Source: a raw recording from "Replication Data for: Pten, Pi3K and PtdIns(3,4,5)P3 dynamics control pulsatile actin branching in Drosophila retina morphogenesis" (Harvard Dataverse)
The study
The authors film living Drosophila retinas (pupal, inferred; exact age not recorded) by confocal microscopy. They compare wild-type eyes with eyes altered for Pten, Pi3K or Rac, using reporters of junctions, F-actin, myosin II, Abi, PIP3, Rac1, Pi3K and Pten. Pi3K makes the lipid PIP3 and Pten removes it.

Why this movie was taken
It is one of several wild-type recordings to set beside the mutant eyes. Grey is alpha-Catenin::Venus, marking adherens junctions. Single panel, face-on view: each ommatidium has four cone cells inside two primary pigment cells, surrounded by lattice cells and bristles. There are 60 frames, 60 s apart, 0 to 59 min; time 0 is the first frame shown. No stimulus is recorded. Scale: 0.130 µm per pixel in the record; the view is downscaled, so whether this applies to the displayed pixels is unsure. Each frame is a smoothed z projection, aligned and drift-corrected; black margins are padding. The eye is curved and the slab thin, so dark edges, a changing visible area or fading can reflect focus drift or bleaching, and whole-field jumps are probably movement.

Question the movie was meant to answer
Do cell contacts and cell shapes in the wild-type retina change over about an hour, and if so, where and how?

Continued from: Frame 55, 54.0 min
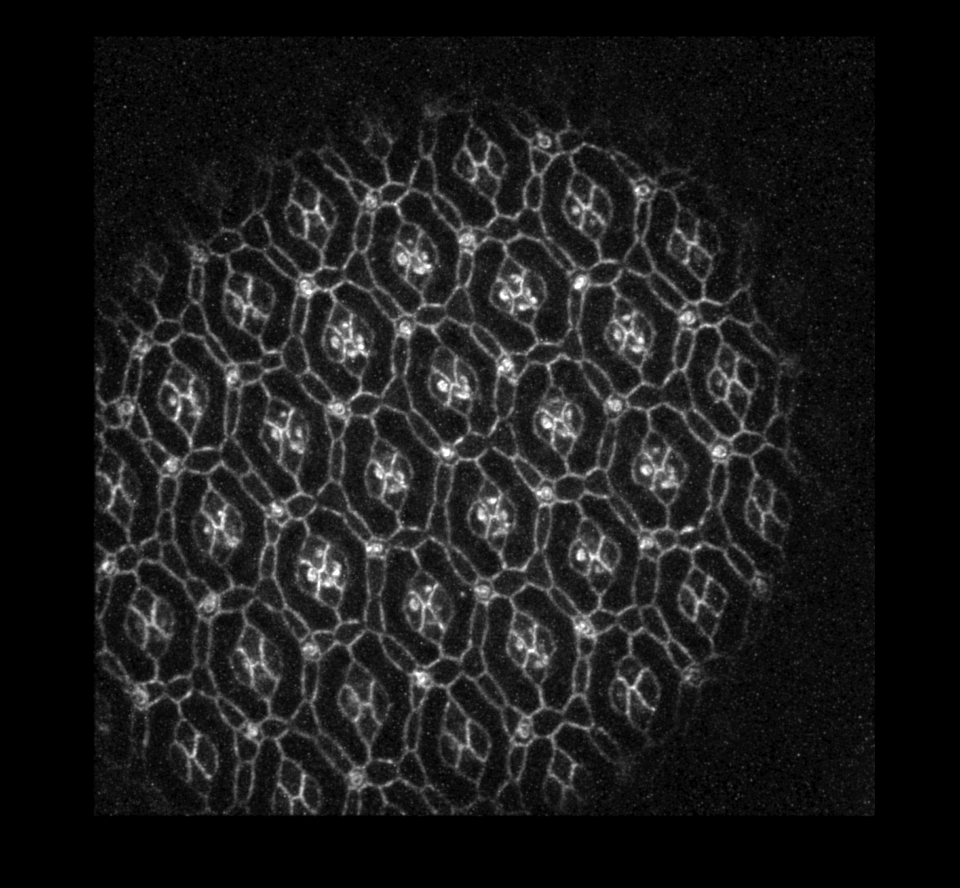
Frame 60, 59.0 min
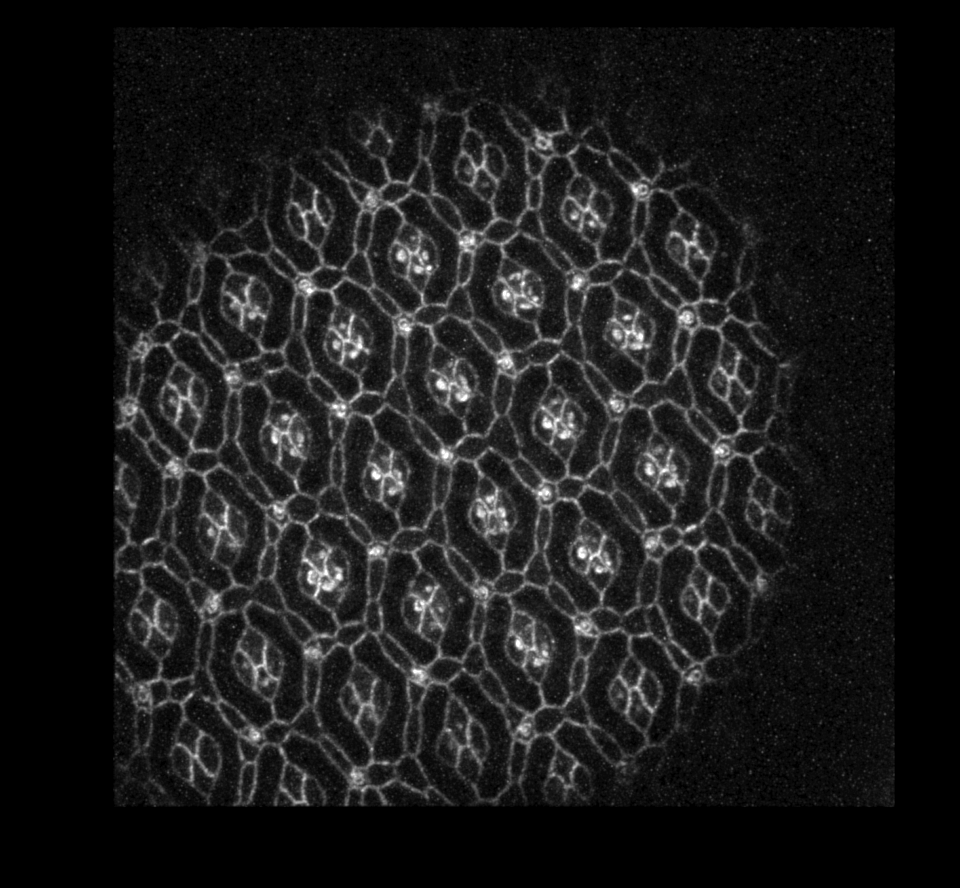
The wild-type lattice ends the hour with no further loss of cells seen in its well-sampled part. The small round cell beside a bristle group that contracted at 40 to 44 minutes now expands, gaining about a quarter or more in area and becoming rounder over the last few minutes, without changing partners. Its contraction and later expansion show that single wild-type lattice cells move in both directions, on a scale of minutes.

Round bodies gain prominence in a few central and lower cone groups while thinning in one near the flank. Cone and lattice outlines fade at one part of the margin and sharpen elsewhere, again favouring a tilt in sampling depth.

Over the hour, then, wild-type contacts change in two ways. Most lattice cells fluctuate reversibly, independently of their neighbours, and end only slightly more elongated. A few sites remodel for good: one neighbour exchange at a corner, one lattice cell lost from a side, and small cells lost beside bristle groups. Together these bring the lattice closer to its final pattern. Balanced contraction and protrusion could drive the fluctuations, but alpha-Catenin reports junction position, not actomyosin, Rac or PIP3 activity, so that mechanism remains untested here.

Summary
The wild-type retina is a packed epithelium held together by adherens junctions, where alpha-Catenin couples cadherin to actin. Four cone cells sit inside two primary pigment cells, and a mostly single-row lattice of secondary, tertiary and bristle cells joins the ommatidia. In other work, actomyosin shortens lattice contacts and protrusive actin expands them, with Pten and Pi3K probably tuning the balance through PIP3 and Rac.

From 0 to 59 min, most cells kept their neighbours, but a few sites remodelled for good. At one corner, two secondary cells lost contact by about 10 min and the tertiary cell gained a third primary neighbour, along a contact that grew until about 30 min. On one side, the smaller of two end-to-end lattice cells shrank from about 25 min and vanished by 45; its neighbour filled the side and met the tertiary cell by 50. At least two small cells beside bristle groups closed, by about 18 and 30 min. Other lattice cells fluctuated in area by about 8%, roughly three times the frame-to-frame scatter.

Round bodies in the cone groups lost about a fifth of their bright area within a minute at 15 min, partly recovered by 23 and lost a quarter at 30. Junctions on one flank dimmed at both steps, so shifts in sampling depth explain these changes best.

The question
Yes, contacts and shapes change, and the movie shows where and partly how. Reversible change is everywhere in the lattice: lengths of lattice contacts vary by about 15%, persist for a few minutes, and areas of neighbouring cells do not vary together, which argues against focus drift. There is little net drift, only a slight elongation of two-thirds of the lattice cells. Lasting change is rare and local, and all of it moves the lattice toward one secondary cell per side and tertiary cells touching three primaries, the refinement known to end at about 30 hours after pupariation (PMC2895643). What drives it is unanswered. Alpha-Catenin marks junctions, not force, death, Rac or PIP3; one-minute sampling could miss faster pulses; depth shifts obscure cone groups and margins; and mutant comparisons need the other movies.

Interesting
The end-to-end cell fluctuated for about 25 min before shrinking steadily for twenty. The switch from reversible pulsing to one-way loss might mark commitment to death, or its neighbours might have won a mechanical contest. I am confident of the loss, unsure of the cause. A caspase reporter with myosin imaging in the same cell would separate these.

Several bristle groups look compact at 0 min and more ring-like later, and in at least one the ring appears as a small neighbouring cell closes. The lost cells could be surplus lattice cells, or bristle-lineage cells closing as a socket cell wraps the shaft; different depth could also contribute. Confidence is low. Depth-matched stacks with a bristle-lineage marker would tell.

The round bodies stay confined to the cone centres, and individual bodies hold their places from 30 to 38 min. They could be photoreceptor-associated junctions beneath the cone cells, which cover the photoreceptors at this stage (PMC1950886), rather than moving vesicles. I am moderately sure they lie deeper, but unsure what they are. Unprojected z stacks with a photoreceptor apical marker and an endosome marker would test this.

